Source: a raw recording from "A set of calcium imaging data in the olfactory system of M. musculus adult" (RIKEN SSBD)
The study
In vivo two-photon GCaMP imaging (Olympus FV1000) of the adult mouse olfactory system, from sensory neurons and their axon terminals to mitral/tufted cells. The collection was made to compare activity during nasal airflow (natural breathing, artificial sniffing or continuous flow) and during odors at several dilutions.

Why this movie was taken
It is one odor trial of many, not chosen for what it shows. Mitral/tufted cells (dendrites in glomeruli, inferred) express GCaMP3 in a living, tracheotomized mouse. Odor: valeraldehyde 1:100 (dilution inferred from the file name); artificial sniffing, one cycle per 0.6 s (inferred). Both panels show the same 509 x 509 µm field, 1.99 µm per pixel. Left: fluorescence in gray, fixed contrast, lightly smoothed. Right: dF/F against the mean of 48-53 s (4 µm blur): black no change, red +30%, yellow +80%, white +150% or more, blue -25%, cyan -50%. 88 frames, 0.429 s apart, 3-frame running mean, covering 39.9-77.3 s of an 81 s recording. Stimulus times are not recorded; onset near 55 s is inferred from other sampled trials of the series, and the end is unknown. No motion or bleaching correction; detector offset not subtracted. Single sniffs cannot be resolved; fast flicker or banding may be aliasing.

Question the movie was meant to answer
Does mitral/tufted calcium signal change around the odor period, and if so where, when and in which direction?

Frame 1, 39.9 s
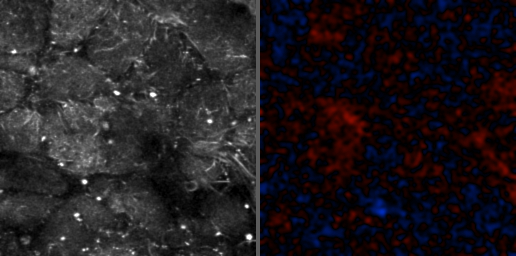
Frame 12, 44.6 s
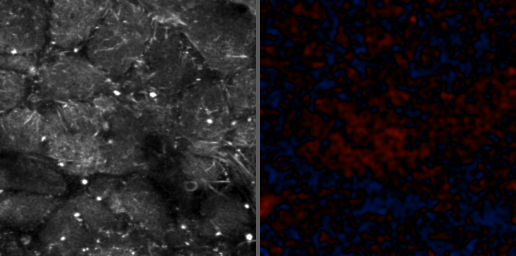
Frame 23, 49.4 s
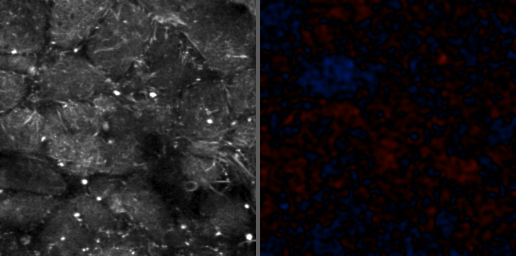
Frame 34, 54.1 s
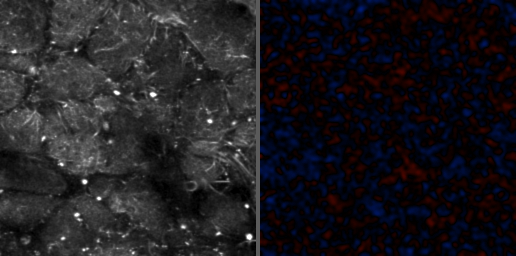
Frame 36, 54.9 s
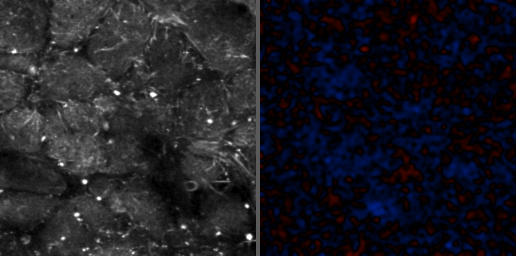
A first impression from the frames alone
The glomerulus with a sniff-like pre-odor rhythm is the one kept suppressed by the odor. Frames: before odor its calcium wavers by about 5-10% with highs roughly 1.5 s apart. From 56.2 s it stays about 9-14% low for more than 10 s, within a sharp border beside a strongly excited neighbour, and shows no clear rebound. Earlier notes report the same suppression in two other trials. Known: a 0.6 s cycle sampled every 0.429 s beats near 1.5 s, and airflow can drive sensory neurons. Inference: the odor may remove airflow-driven tonic firing, so the depth of suppression could reflect how much airflow drive a channel had. Inhibition of the tuft, or odor antagonism at the receptor, would look the same here.

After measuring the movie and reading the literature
Spots dimmed by odor had pulsed with air
In one field of a mouse's smell centre, all six regions that dimmed when an odor arrived were among the fifteen that had pulsed most with each puff of plain air, but six of those fifteen brightened strongly instead, so pulsing allows dimming rather than predicting it.

Mitral and tufted cells in olfactory-bulb glomeruli can follow airflow as well as odor. The first reader saw a central glomerulus waver every 1.5 s before valeraldehyde and then stay dim. Both parts are real and repeat in 3 of 3 trials of this one field. The decisive causal tests (continuous or no airflow, sensory terminals, other odors) cannot be run on the movies offered, and a graded prediction of the odor response from rhythm was tried and failed.

The wavering is a sniff-rate signal seen through slow sampling. Lower rows are scanned later, so an aliased 1.67 Hz signal should shift phase by -1.01 degrees per row and a true 0.66 Hz signal by +0.40; measured values were -0.94, -1.14 and -0.98. Aliasing and averaging thus make the apparent period and shrink the ripple about five-fold, but cannot place it in particular glomeruli. Motion is small.

The link with suppression goes beyond the chosen glomerulus. Of 40 parcels, 15 have a rhythm of at least 1%: 6 of these dim and 6 are excited by over 20%. Of the other 25, none dims. The pixel map agrees in every trial and without the central glomerulus and the vessel region; resting brightness does not explain it, though a 1.0 Hz control is weakly enriched as well. So rhythm looks necessary for visible suppression, not sufficient. The plainest reading is that only an already active glomerulus has calcium to lose.

Does odor remove the airflow-driven activity? In 3 of 5 suppressed patches the rhythm falls to noise and in a fourth nearly so, while excited glomeruli gain rhythm in the same window. The fifth, the reader's own glomerulus, dims by 10-17% but keeps about 60-80% of its rhythm. Scattered light from an excited neighbour could add to this, because the phases are similar, but the rhythm does not fall off steeply with distance from it. Inhibition in the bulb, or partial loss of input, would fit there. Depth does not follow rhythm, and afterwards the rhythm fails to return in one patch and returns by half in another.

I hold reduced sniff-driven activity as the main cause at 0.7, with receptor antagonism and circuit inhibition not separable. That the rhythm comes from airflow is inferred.

The likely source, Iwata and colleagues 2017, could not be opened; citing papers say that it reported airflow responses by glomerulus. The nearest paper opened, PMC13116878, already argues that basal, partly airflow-evoked activity permits odor responses by decreases, and baseline dependence of detectable suppression is known. What is left is a count in one field, one mouse and one odor.

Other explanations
1. Pure floor effect: any mechanism of inhibition shows only where there is ongoing activity, so the coincidence with rhythm says nothing about mechanism. For: 0 of 25 weakly rhythmic parcels are suppressed, while the 15 rhythmic ones split 6 suppressed, 6 strongly excited, 3 neither. Against: nothing here; it is compatible with the favoured account. Likelihood 0.6 as a sufficient account.
2. Inhibition of the tuft by bulb circuits. For: the main central patch dims but stays rhythmic; neighbours are strongly excited. Against: loss of rhythm in the other patches is not specific to it. Likelihood 0.45 as the site.
3. Odor antagonism at the receptor. For: mean and rhythm fall together in 4 of 5 patches. Against: only dendrites are imaged. Likelihood 0.35 as the site.
4. The persisting central rhythm is scattered light from the excited crescent beside it. For: the odor-time phases of the two agree within about 25 deg, and the small phase change moves toward the crescent, so phase cannot exclude it. Against: the ratio of odor to pre-odor rhythm is nearly flat across 40 columns (main trial 0.61-0.75, not steeply falling from the crescent), and the upper-left patch next to another strongly rhythmic excited glomerulus shows none. Likelihood 0.15.
5. Motion, focus, hemodynamics or detector. For: one patch is a dark vessel region, low F0. Against: result holds without it; displacement is small. Likelihood 0.03.
6. Heartbeat alias. Against: raster slope fits 1.667 Hz, excited glomeruli gain the rhythm with odor. Likelihood 0.02.

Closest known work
Nearest opened: PMC13116878 (passages). Basal glomerular activity in awake mice is uneven and partly airflow-evoked, and the authors argue that it enables odor responses by graded decreases ('Inhibited-glomeruli'). Same: basal activity sets room for suppression. Differs: no per-glomerulus sniff rhythm against response sign in the passages read. Left as new: only the map-level count in one field (6 of 15 rhythmic, 0 of 25 others) and loss of rhythm in 4 of 5 patches.
PMC6597857 (opened, passages): odor suppression detectable depending on baseline activity of single mitral/tufted cells. Differs: 0.25 Hz inhalation, single cells.
PMC7378796 (opened, passages): sniff-locking of terminals and mitral/tufted cells. Differs: odor suppression not related to it in passages read.
PMC7335155 (opened, passages): antagonism in sensory neurons with mixtures; cites Inagaki 2020. Differs: mixtures.
PMC3027679 (opened, passages): flow entrains mitral/tufted spiking. Differs: no glomerular map.
PMC3610170 (opened, passages): sniff-locked odor responses in glomerular calcium. Differs: no such comparison in passages read.
Iwata 2017, Economo 2016, Inagaki 2020: not opened.

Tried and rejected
Real 0.66 Hz oscillation: rejected. Motion: rejected. Resting brightness as predictor: rejected. Result carried by the central glomerulus or the vessel alone: rejected. Graded law across glomeruli: failed. Depth proportional to rhythm: failed. Abolition of rhythm in every suppressed patch: failed, 1 of 5 keeps it. My earlier argument that phase excludes scattered light in that patch: withdrawn, the neighbour has nearly the same phase. Unexplained: 1.0 Hz enrichment (p 0.0075). Processing: the running mean and aliasing create the apparent 1.5 s period and shrink it five-fold, but cannot create its location; dF/F against a 5 s baseline without offset subtraction makes absolute depths and amplitudes, mainly in dark areas, approximate. Parcels come from clustering on the same odor responses, so counts are descriptive; shift tests treat the field as periodic.

